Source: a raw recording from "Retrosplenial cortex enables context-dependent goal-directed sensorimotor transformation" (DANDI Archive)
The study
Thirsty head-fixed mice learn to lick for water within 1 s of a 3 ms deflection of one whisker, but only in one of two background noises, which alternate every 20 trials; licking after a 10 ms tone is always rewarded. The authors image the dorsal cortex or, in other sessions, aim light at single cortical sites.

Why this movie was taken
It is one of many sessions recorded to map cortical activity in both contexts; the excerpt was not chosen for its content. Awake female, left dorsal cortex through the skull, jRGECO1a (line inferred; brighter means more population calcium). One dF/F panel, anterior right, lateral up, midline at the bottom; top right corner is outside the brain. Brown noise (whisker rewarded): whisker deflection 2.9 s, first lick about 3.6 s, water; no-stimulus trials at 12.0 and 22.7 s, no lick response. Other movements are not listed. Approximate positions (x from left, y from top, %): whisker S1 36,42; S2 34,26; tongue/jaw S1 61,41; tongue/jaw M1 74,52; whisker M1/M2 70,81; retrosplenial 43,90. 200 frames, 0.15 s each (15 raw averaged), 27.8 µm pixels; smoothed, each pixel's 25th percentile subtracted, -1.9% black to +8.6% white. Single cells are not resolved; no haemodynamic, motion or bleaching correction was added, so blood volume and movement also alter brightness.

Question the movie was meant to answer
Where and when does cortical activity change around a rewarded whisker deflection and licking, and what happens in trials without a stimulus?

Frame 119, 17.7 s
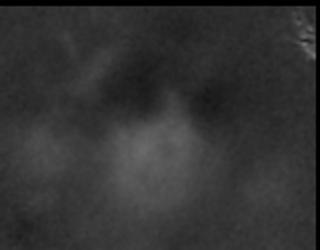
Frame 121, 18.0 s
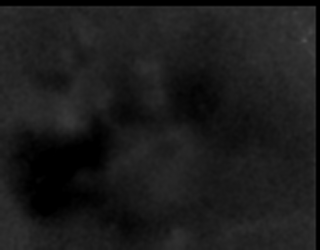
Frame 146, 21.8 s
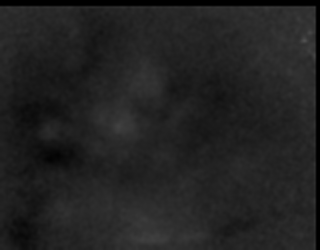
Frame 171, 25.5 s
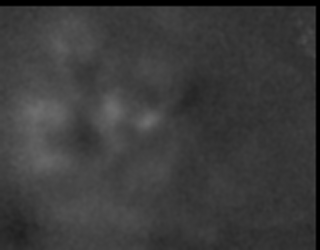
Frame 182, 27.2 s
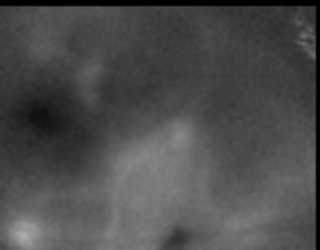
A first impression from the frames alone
Posterior cortex tends to fall silent just after a limb or trunk burst. The notes treat limb bursts and posterior pauses as two recurring events, but their order looks regular. Limb activity at 17.7 s is followed by collapse at 17.9-18.0 s, 23.2 by 23.6, 24.0 by 24.9, 25.7 by 26.4, and 28.8 by 29.0 s. Weak limb brightening at 20.4 s likewise comes before the 20.6 s trough. Earlier, the re-brightening near 0.6 s precedes the 1.05 s collapse, and the deflection burst precedes the posterior-edge pause at 3.9 s. Inference: a brief movement, or the input that drives it, may synchronise posterior populations into a pause. A blink or eye movement, or an arousal transient, could also link them. The pairing is imperfect: the 9.0 s burst is followed by posterior activity, and the 2.4 s trough follows no clear burst. Both events are frequent, so chance pairing is possible, and displacement at movement could contribute.

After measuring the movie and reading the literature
Posterior dimming after limb bursts: chance not excluded
The back of this mouse's cortex sometimes goes briefly dark just after the limb area flashes (9 of 13 flashes within 0.9 s), but dark patches are so frequent that about 9 of 13 are expected by chance, and five other recordings show no such order.

Not testable here: limb, eyelid and pupil video are missing, so no behavioural cause can be checked, and the only session sample is 30 s. What can be tested, the order itself, mostly came out at chance.

The first reader saw limb and trunk cortex flash and, a fraction of a second later, the back of the cortex go dark. Four of the eight listed pairs are clear, for example a flash at 17.7 s and a sharply bounded dark patch at 18.0 s; three unlisted bursts are also followed by dark patches. Four listed pairs are poor, and four unlisted bursts have no dark patch within 0.9 s.

Posterior troughs are common. Within 0.9 s, 9 of 13 bursts are followed by one, against 9.2 expected; in the reader's window 8 of 10 are, against 79%. The average posterior signal after a burst stays inside the shuffled range. A dip of 1.5% after 70% of bursts would have been found nine times in ten, after 30% only one time in three, so a weak link remains possible. In the raw signal the shortest lag shows a borderline excess (6 of 13 against 23%, p 0.04); without the slow trend it is 5 of 13, p 0.29. None of five other movies shows an excess, including one of the same mouse.

Some results point the other way. Posterior cortex is brighter before than after limb bursts in this clip (p 0.016), a contrast I chose after seeing the data; it is absent elsewhere. An apparent posterior lead did not survive a symmetric window (8 of 13, p 0.13). In two other mice past limb signal helps predict the posterior signal, but not once the signal shared by all cortex is removed. Limb and posterior cortex tend to brighten together, which by itself makes a fall afterwards more likely than before.

The ingredients are probably genuine. Limb bursts coincide with flicker outside the brain, a rough sign of movement; troughs on average do not. Fast posterior patches are strong in four of four calcium clips and weak in the single tdTomato clip. That they are neuronal pauses is inferred.

The source paper, in the passages read, does not describe the pairing. The nearest result is the biphasic effect of running on visual cortex over seconds (PMC5883328). I conclude that the claimed tendency is most likely coincidence between two frequent events, made to look regular by a generous lag and a short excerpt.

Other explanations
1. Shared activation then decay: limb and posterior cortex brighten in one pattern and the posterior part falls, sometimes below baseline (about 18%). For: limb-posterior correlation peaks at or near zero lag in every clip (0.39 to 0.82 in calcium clips); bright-before/dim-after contrast here. Against: that contrast is confined to 1 of 6 clips, and the posterior lead fails the symmetric test (p 0.13).

2. A movement, its drive, a blink or arousal causes a posterior pause (about 9%). The needed video is unavailable. For: flicker outside the brain, a crude movement proxy, rises at limb bursts by 1.25-1.57 SD; the short-lag excess; and in 2 of 4 calcium clips past limb signal improves prediction of the posterior signal (gain 0.043, p 0.017; gain 0.076, p below 1/180), with a positive then a negative coefficient. Against: that gain disappears after global-signal regression (p 0.92, 0.25), is absent in this clip (p 0.44) and in the same mouse's other clip (p 0.17); the proxy is flat at troughs (within 0.3 SD), although an average over 26 troughs would dilute a link confined to a few.

3. Displacement, blood volume or processing makes the dark patches (about 3%). Against: flat proxy at troughs, 1-2 frame patches not following vessels, weaker in tdTomato. Caveats: no registration; the tdTomato clip is one other mouse.

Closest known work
Nearest: PMC5883328 (opened, passages). Widefield voltage imaging; running depolarises then hyperpolarises V1 and auditory cortex, only hyperpolarises barrel cortex and LM, and is biphasic in limb motor cortex. Same: movement-related limb-area activation with later or opposite posterior change. Different: seconds-long running filters, not sub-second patchy calcium troughs.
PMC9876570 (opened, passages): awake hippocampal ripples bring brief neocortical voltage deactivation, strongest in retrosplenial cortex; some ripples are followed by movement and ripples with EMG within 500 ms were excluded. Different: ripple-locked, movement after rather than before.
PMC10015011 (opened, passages): many local wave patterns in awake cortex. Different: voltage, no limb-burst trigger.
PMC12632314 and PMC4686423 (not opened; search openings): induced OFF periods or local slow waves.
Left as new: nothing established; a sub-second limb-then-posterior order would be the new part, and it did not pass the tests here.

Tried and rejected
Three trough measures, three burst thresholds, three lag windows, whole clip and quiet window, and bursts away from task events. Only the shortest lag in the raw signal is suggestive. Bursts in six other regions as triggers predict no trough. My first reading, that the posterior event leads (10/13), came from a window longer before than after; the symmetric test gives 8/13, p 0.13, so I withdrew it. Global-signal regression gives negative limb-posterior correlations peaking at zero lag in the calcium clips, which regression can itself create. Shift estimation failed.
Processing: subtracting a fixed per-pixel percentile cannot create the order. Averaging 15 frames (0.15 s) blurs order at one-frame lags, where the only excess lies. Clipping at -1.9% hides trough depth (1.4% of posterior pixels). Selecting one 30 s excerpt, and selecting pairs within it, can create an apparent rule. All p values are uncorrected.

